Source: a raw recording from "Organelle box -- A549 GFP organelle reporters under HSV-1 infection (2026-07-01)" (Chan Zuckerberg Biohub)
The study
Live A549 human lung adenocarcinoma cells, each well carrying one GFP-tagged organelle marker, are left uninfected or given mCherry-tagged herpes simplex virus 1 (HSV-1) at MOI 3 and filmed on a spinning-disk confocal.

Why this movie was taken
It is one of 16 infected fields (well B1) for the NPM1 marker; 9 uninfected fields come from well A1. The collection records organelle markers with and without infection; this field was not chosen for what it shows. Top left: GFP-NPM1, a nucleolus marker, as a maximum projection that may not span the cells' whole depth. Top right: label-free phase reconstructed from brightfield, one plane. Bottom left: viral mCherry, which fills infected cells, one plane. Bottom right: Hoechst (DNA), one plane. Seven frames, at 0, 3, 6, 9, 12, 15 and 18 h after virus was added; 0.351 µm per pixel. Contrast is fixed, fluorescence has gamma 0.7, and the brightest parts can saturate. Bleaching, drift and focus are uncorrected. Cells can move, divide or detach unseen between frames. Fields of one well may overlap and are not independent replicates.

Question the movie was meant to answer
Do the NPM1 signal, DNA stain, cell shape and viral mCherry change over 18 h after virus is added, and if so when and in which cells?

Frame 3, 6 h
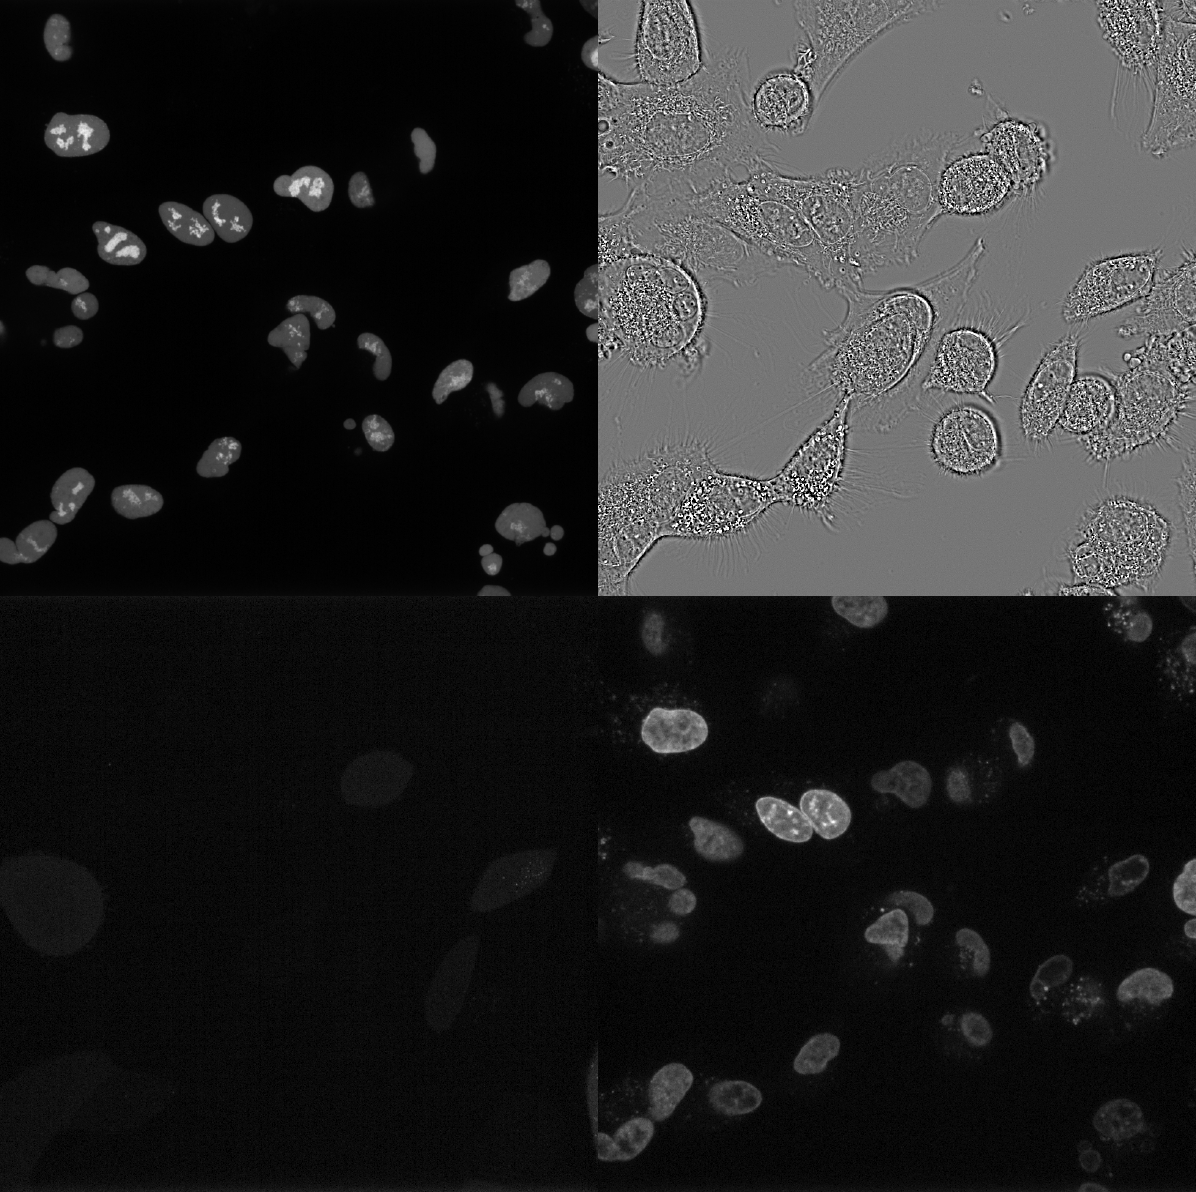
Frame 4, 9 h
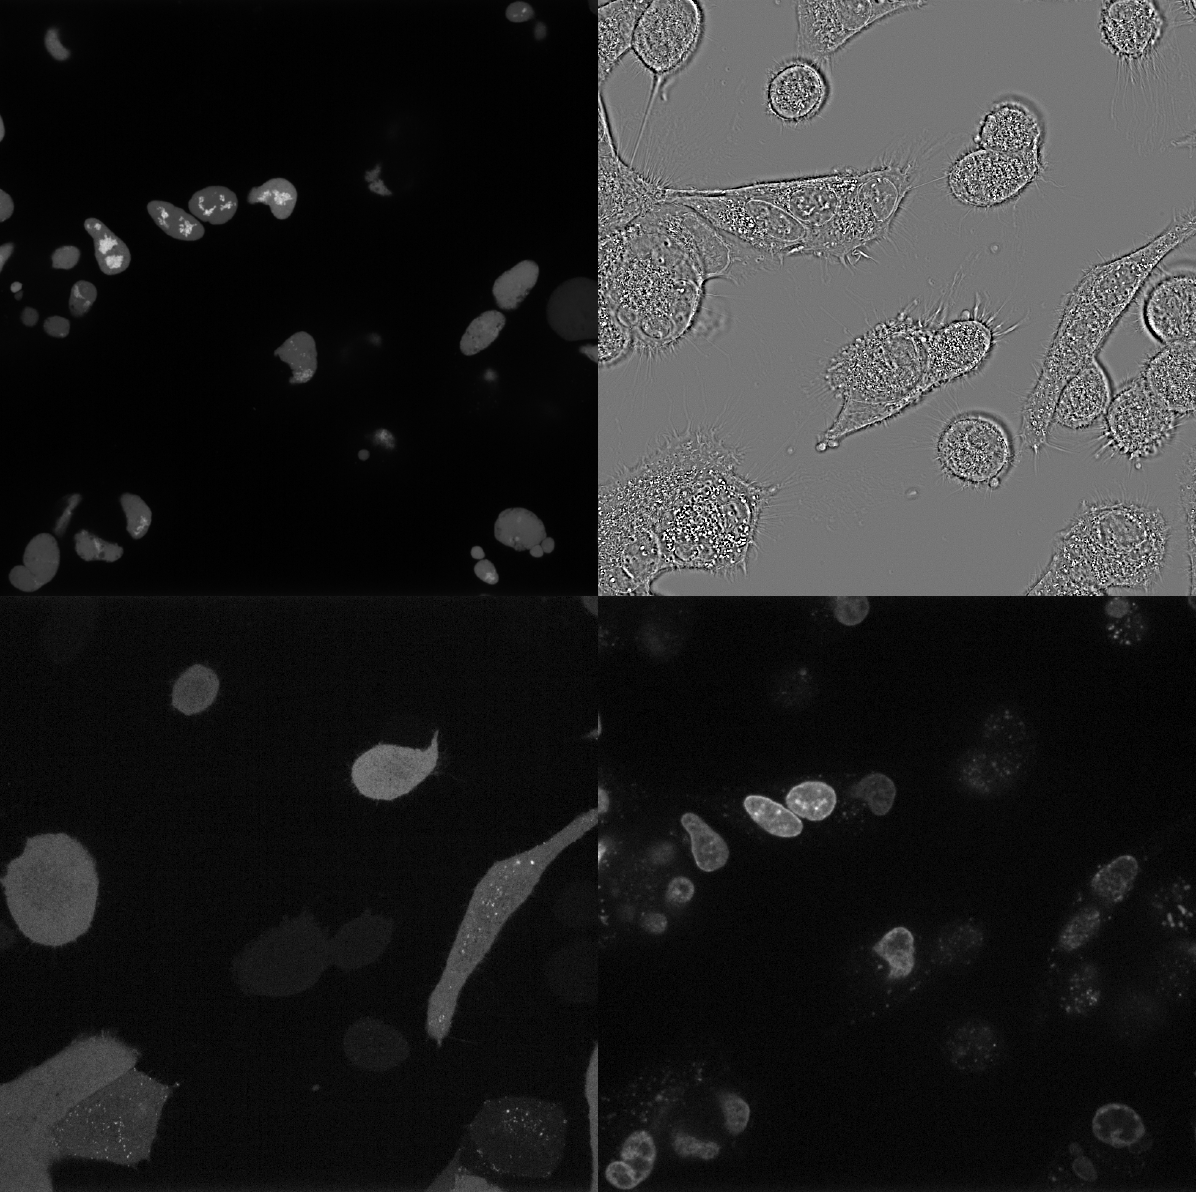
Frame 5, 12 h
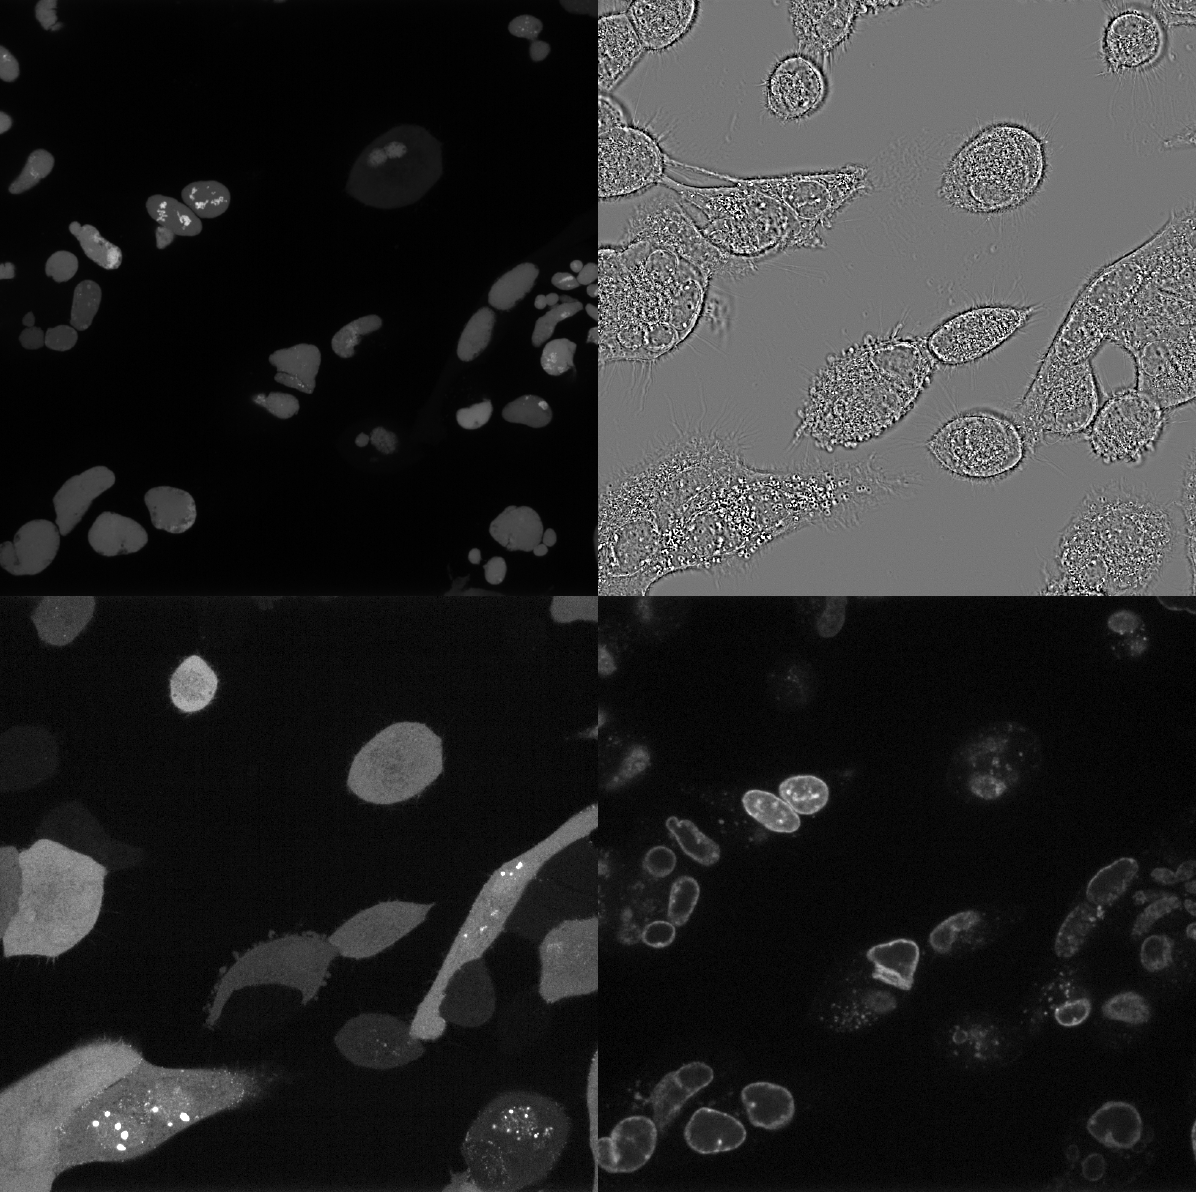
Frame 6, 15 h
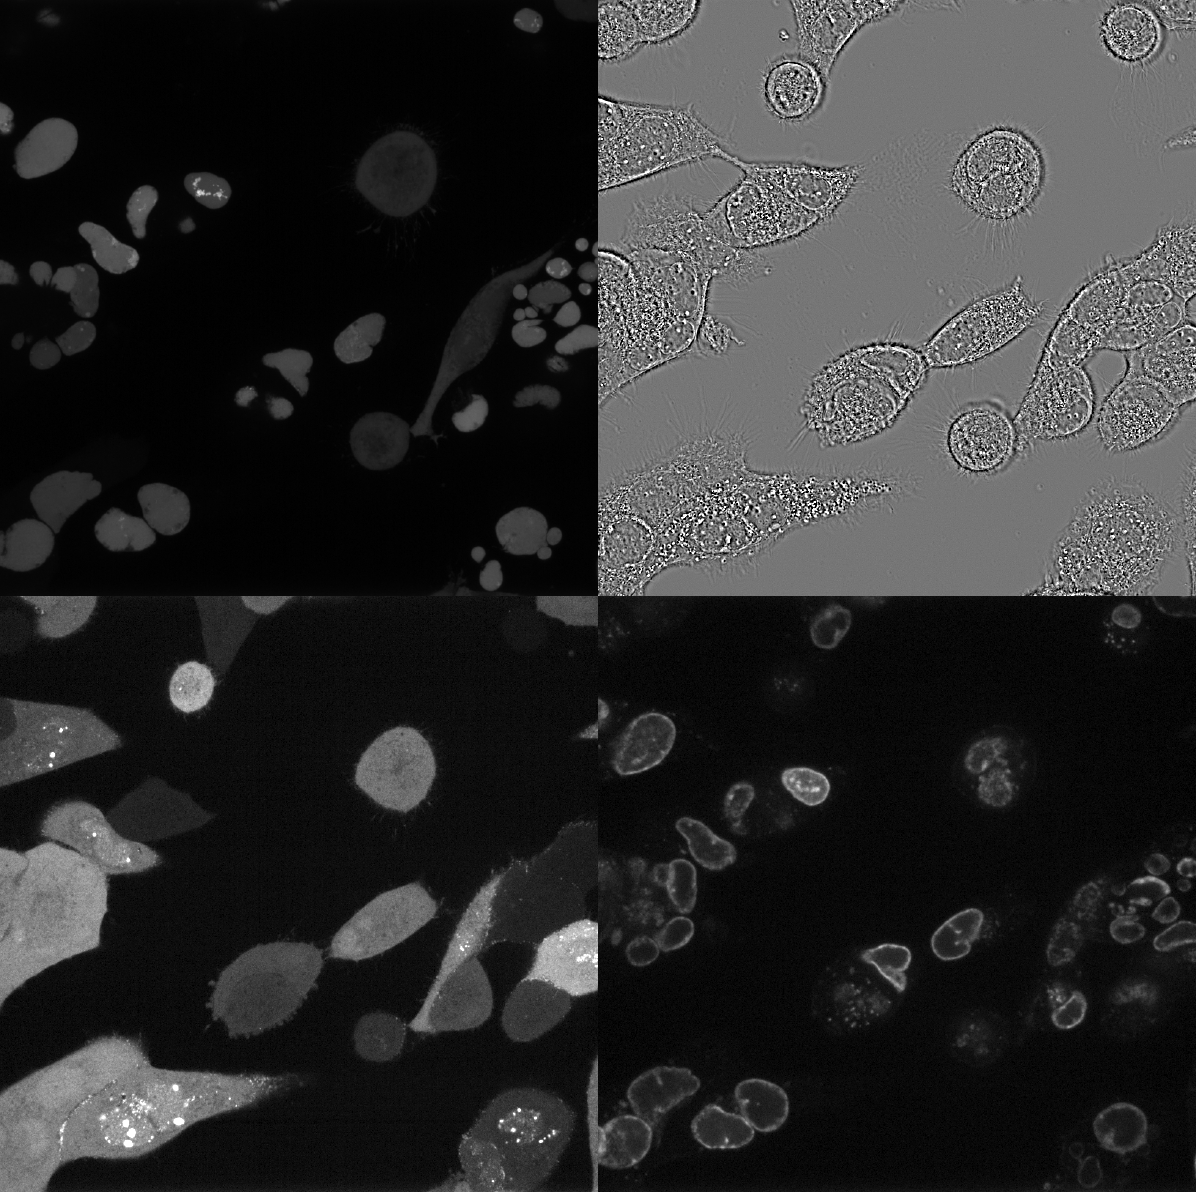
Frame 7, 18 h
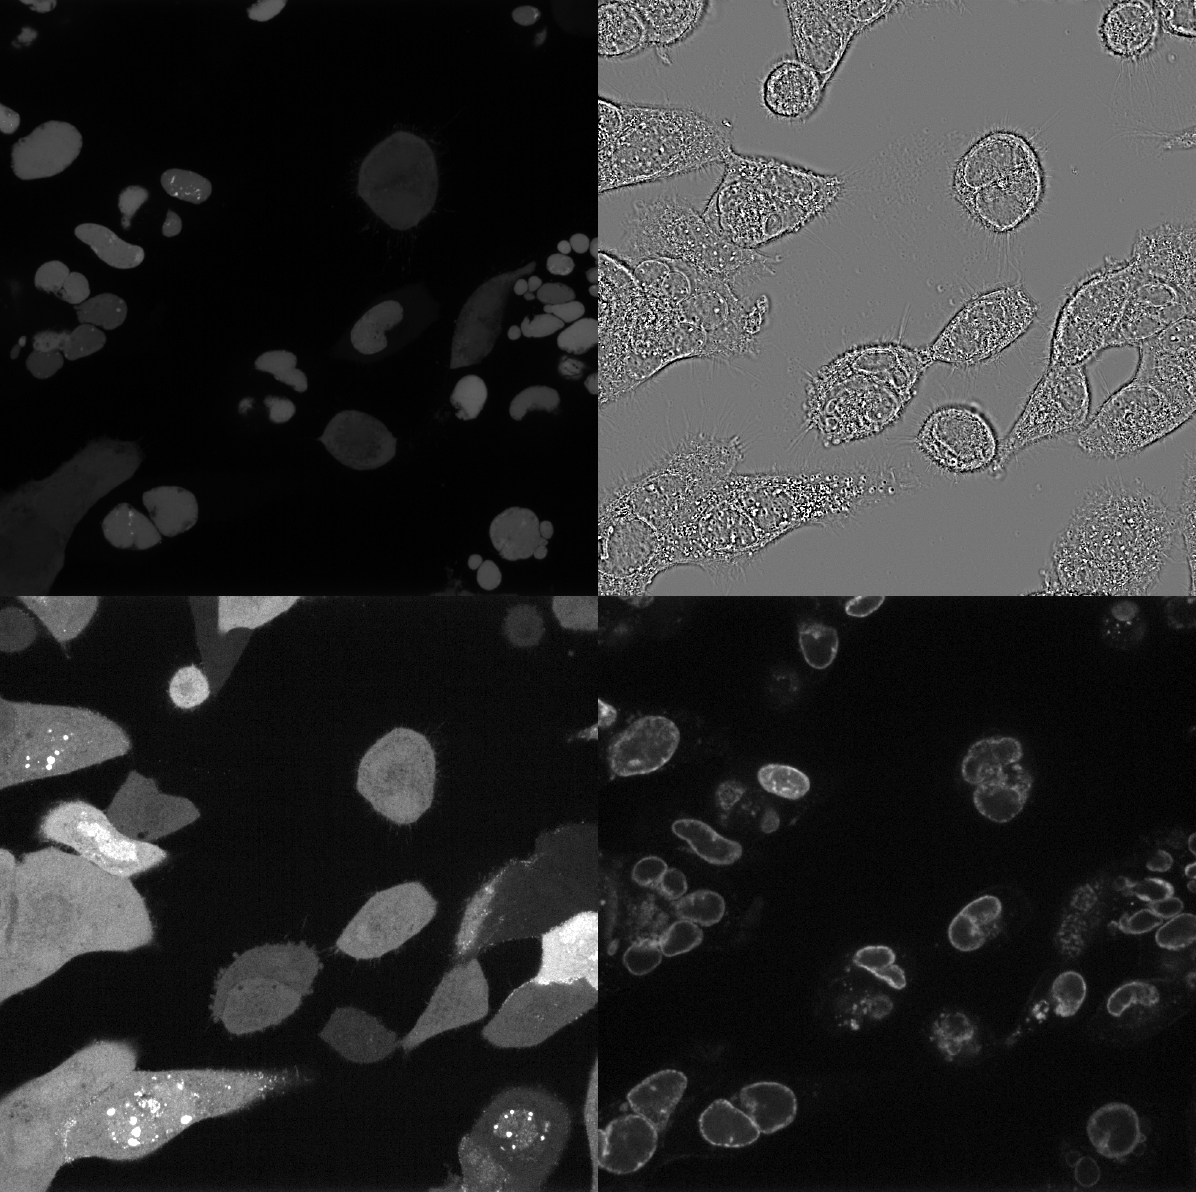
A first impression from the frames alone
A possible cell-in-cell pair in which the inner body starts dark and later overtakes its host in mCherry. Seen: at 12 h mCherry skirts a dark round body. By 15 h that body has filled but is dimmer than its surroundings, and at 18 h it is slightly brighter; the border stays sharp and it has its own nucleus. Inference: the cytoplasms remain separate, so this fits an overlapping or engulfed cell with its own later expression, rather than fusion. If the body is truly enclosed, virus may pass from host to inner cell, or the inner cell may have been infected earlier and delayed.

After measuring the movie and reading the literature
Overlapping infected neighbours light up hours apart
A dark round cell cupped by a brighter infected neighbour is a separate cell that shows the viral red signal about three hours later and ends slightly brighter, and in the one plane filmed it is only about half surrounded.

First, the limits: enclosure cannot be settled here, because mCherry, phase and Hoechst are single planes and there is no membrane or outside-accessible dye. Whether virus passed from one cell to the other is untested.

The event itself is real, in this one pair. At 12 h an infected cell forms an mCherry crescent around a round cell that cannot be told from empty field. The round cell then rises from 0.4 to 23 to 40 above background, while the host measures about 24–28, 34–42 and 34–37. It ends 10–20% brighter. Part of the host dims after 15 h, so focus or bleaching may add to that small final margin, but not to the large rise. The border remains sharp and the round cell has its own nuclear NPM1 signal, lobed or double. Fusion or leakage would not leave a sharp step with the recipient brighter than the source, so the reader's idea of separate cytoplasms is well supported.

What could be tested about enclosure came out against it in the imaged plane. At 12 h a bright rim covers 44–57% of the perimeter; the same test gives 100% for a ringed body in B_1_15. My earlier figure of 67% was inflated by rays that reached other cells. At 18 h the body itself reaches about half of the outer margin measured, though a rim thinner than about 1 µm could hide. Phase suggests the dark cell was already against the host at 9 h, but its nucleus is not visible then. The host nucleus was irregular by 6 h, so its shape does not show that it was later pushed in.

The delay looks ordinary. The body rises by about 23 units over 12–15 h, much as the host did by about 20 over 9–12 h. Among six cupped pairs measured by eye-selection in four fields of one well, the dark member filled later in 6 of 6, but overtook its partner in 1 of 6. So late filling repeats in these fields; overtaking does not. The controls have no mCherry and cannot test either.

The record has no paper. The nearest paper opened reports that mCherry HSV-1 at MOI 5 starts to show more than 3 h apart among cells. What is left is the overlap geometry. GFP is a maximum projection and could place nuclei from different depths side by side; mCherry is one plane, so it could cut an enclosed cell to look open only if the rim there were very thin or the enclosure tilted. The 3 h spacing also hides how the cells came together. My best reading is overlapping neighbours with staggered viral expression, about 82% likely.

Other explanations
Complete engulfment (entosis-like): about 9%. For: rounded body, concave host. Against: rim on about half the perimeter at 12 h and body-level outer margin at 18 h. Not excluded out of plane or for a very thin rim. The indented host nucleus is not evidence for it: that nucleus was already irregular at 6 h.
Partial invasion that never closes: about 7%; not separable from overlap here.
One cytoplasm with a vacuole: under 1%; the body has its own nucleus and ends brighter.
Fusion or leak from the host: about 1%; the sharp step persists and the body ends brighter than the supposed source.
Virus passed from host to body: untested. At MOI 3 both may have been infected by input virus.
Focus or bleaching: could account for part of the final 10–20% difference, not for a rise from background to 40.

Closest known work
PMC5671993 (opened in part), the nearest: mCherry HSV-1 at MOI 5, single-cell time-lapse; red fluorescence starts more than 3 h apart among cells. Same: staggered onset. Differs: no overlapping pairs described in the passages read. What is left as new: only the geometry of this pair, which is ordinary overlap on the best reading.
PMC10374626 (opened in part): cell-to-cell variability of HSV-1 transcripts independent of virus load, HeLa. Differs: not pairs.
PMC6249643 (opened in part): HSV-1 cytopathic change from 8–10 h, HeLa. Differs: not pairs.
PMC7563411 (opened in part): entosis criteria (one cell within another, crescent host nucleus, large vacuole); full inclusion and vacuole are not seen here.
PMC5505699 (abstract only): mitotic entosis without virus.
Searches on virus and cell-in-cell gave no match; they cover titles and abstracts only.

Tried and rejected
Corrected on recheck: the 67% rim figure (long rays reached other cells) is now 44–57%; the claim that the adjacent left pair changes order between 15 and 18 h is withdrawn, as it was about equal at 15 h. Other 75 px ray values in a check (B_1_9 0.38, 0.92 and 0.72; B_1_13 0.53) may have the same fault and are not used. Nuclear tracking from 6 to 12 h was inconclusive. Saturation and gamma do not explain the main pair. Isolated cell D peaked at 25 and fell to 23, so some dimming occurs in places.

